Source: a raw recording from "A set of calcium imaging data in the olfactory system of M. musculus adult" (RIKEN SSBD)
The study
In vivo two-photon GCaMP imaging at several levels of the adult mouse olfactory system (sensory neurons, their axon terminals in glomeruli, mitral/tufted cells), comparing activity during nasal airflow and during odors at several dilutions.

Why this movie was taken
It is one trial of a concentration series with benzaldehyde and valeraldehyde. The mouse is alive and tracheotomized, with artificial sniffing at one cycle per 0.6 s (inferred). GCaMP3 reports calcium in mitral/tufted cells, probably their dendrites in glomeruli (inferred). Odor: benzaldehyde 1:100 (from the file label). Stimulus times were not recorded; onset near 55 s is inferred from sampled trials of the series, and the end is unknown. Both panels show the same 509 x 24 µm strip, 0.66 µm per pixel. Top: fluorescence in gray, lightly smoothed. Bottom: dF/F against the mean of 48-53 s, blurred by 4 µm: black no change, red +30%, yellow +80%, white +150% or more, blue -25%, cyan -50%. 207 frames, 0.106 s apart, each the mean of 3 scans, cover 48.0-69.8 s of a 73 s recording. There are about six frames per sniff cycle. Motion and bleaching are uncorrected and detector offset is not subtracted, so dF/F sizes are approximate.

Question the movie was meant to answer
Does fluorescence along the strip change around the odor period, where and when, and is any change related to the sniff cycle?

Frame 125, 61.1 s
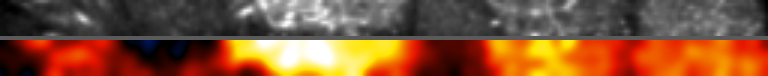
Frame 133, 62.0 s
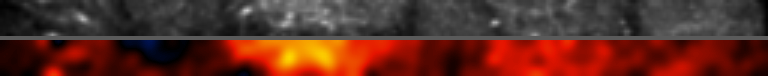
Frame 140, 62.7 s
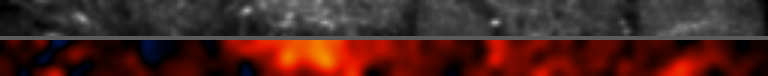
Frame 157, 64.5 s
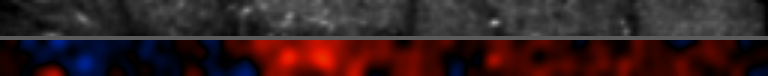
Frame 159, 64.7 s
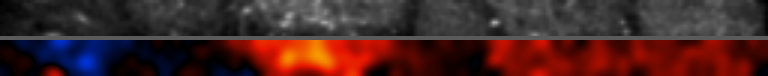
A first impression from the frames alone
Persistent glomerulus moves half a sniff cycle at odor decline while the first end keeps its schedule. Seen: during odor the core and first end peak together (near 58.5, 59.0, 59.7, 60.3, 60.9 s). The core then pauses in its fall at 61.7-61.8 s and peaks near 62.4, 63.0, 63.6, 64.2 and 64.7 s. The first end is low at those times (62.3, 62.9, 63.6, 64.7, 68.3 s). The switch takes about one or two sniffs. Notes say it recurs at 1:300 and 1:900. Known: output cells can shift sniff phase with odor. Inference: an abrupt flip in one glomerulus could mean either that drive moves between inhalation and exhalation odor or airflow, or that local inhibition is released. A gradual loss of odor would more simply predict a gradual drift.

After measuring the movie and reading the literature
One glomerulus flips sniff timing as odor fades
In one mouse, a single odor-responsive glomerulus pulses at one point of the artificial sniff during odor and, within about two sniffs of the odor fading, at a very different point; this happened in all four trials in which it responded well, and why is untested.

The cause of this effect cannot be tested here: there are no pump or valve times, air-only trials, sensory-terminal recordings or drug controls, and all trials show one strip of one mouse. What can be said concerns one glomerulus.

Air is pumped through the nose about every 0.6 s, and calcium in bulb output cells pulses with it. While benzaldehyde 1:100 is active, the persistent glomerulus peaks with the left end of the strip; at odor decline it misses a beat and then peaks when the left end is low. Its phase goes from 44 to -137 deg against the pre-odor clock in at most about two cycles, its amplitude dipping to 0.14 before recovering to 0.30. A phase change at offset occurs in 4 of 4 trials in which it responds well: 161, 174, 137 and 111 deg in size, so about half a cycle in two of them. In the fifth, weakly driven trial it is 21 deg. Indicator decay does not reproduce it, nor do lateral motion or the averaging of three scans, which treats all periods alike and keeps 95% of the amplitude.

The left end is not a safe neural comparison: its pulse is nearly a fixed percentage of brightness in several trials, though not all, as pump-locked axial movement might give.

The late phase lies within 23 deg of the glomerulus's own pre-odor phase in 4 of 4 responding trials. But that pre-odor rhythm is clear in only one of them, modest in two and not above noise in one, and where it is clear a 19 deg mismatch remains. Other regions return to within 45 deg of their baseline phase in only 1 of 9 measurable cases. I therefore put return to an airflow-set phase at about 50% for this glomerulus, and make no claim for the others. An exchange of two nearly opposite rhythms would give the abrupt flip and the dip without any sudden switch in inhibition. Residual odor at another phase and circuit after-effects remain open, and the post-odor rhythm, 4.8-24 times the pre-odor one, favors one of them as a contributor. That enlargement is not general: the first glomerulus also responded strongly, yet its rhythm shrank in 5 of 5 trials.

The nearest paper opened, PMC7378796, describes sniff-locked phases, but no offset flip in the passages read. It cites Iwata et al. 2017, the probable source, which I could not open; from memory that paper reports odor-evoked phase shifts from an airflow rhythm. The remaining addition is the fast offset switch in one glomerulus, which that paper may already show.

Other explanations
(1) Residual odor reaching the nose at another phase (desorption, exhalation flow), about 25%. For: the core's mean stays high after offset (0.9 dF/F at 62 s, 0.17 by 68 s); enlarged rhythm; late phase shared by core, E and F whatever their pre-odor phase. Against: match with the core's pre-odor phase; in Val100 the rhythm stays 0.32-0.35 to the end. Not excluded.
(2) Circuit change, release of inhibition or after-discharge, about 20% as main cause. For: amplitude larger than before odor. Not testable here.
(3) Indicator decay on a falling baseline, under 3%: failed in deconvolution and simulation.
(4) Motion, brightness or averaging artefact in the core, under 3% for the flip: modulation changes 1.0, 9.6, 14.4, 7.7% across windows and is confined to the glomerulus; 3-scan averaging treats all windows alike. The same kind of artefact is plausible for the first end (about 60%; not uniform across trials).
(5) Pump timing jump, under 2%: the first end keeps the same clock before and after; core and E/F shift by different amounts, -161 versus 94 and 70 deg in Bz100.

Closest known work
Nearest opened: PMC7378796 (passages). Same: sniff-locked preferred phase in sensory terminals and mitral/tufted calcium, and it cites population sniff-locking under artificial airflow. Left as new: a phase switch in one glomerulus at odor offset, 4 of 4 responding trials, not in the passages read.
Likely nearest of all: Iwata et al. 2017 (not in PMC, not opened; memory): odor-evoked phase shift from an airflow phase, probably same data. If it plots offset, nothing is left as new.
PMC6597857 (passages): artificial inhalation, two-photon; clean-air responses in 9.5% of superficial tufted cells; small post-odor transients ascribed to incomplete odor clearance, which favors rival 1.
PMC3610170 (passages): glomerular mitral/tufted calcium predicted from sniffs; offset responses tied to sniff bursts.
PMC3027679 (passages): imposed nasal flow rate reshapes rat bulb responses.
PMC7485133 (passages): discharge can outlast odor; tufted and mitral cells differ in respiratory phase.

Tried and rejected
Slow phase drift of about 45 deg in 20 s: clock error, 1.667 assumed versus about 1.673 Hz. Indicator decay, lateral motion (first attempt in a check stopped on a library argument), clipping, 3-scan averaging, pump jump. Rejected as too wide: 'all glomeruli return to their airflow phase' (1 of 9 measurable cases outside the core) and 'strong response enlarges the later rhythm' (shrinks in B, 5 of 5). First end as a purely neural reference: unsafe.

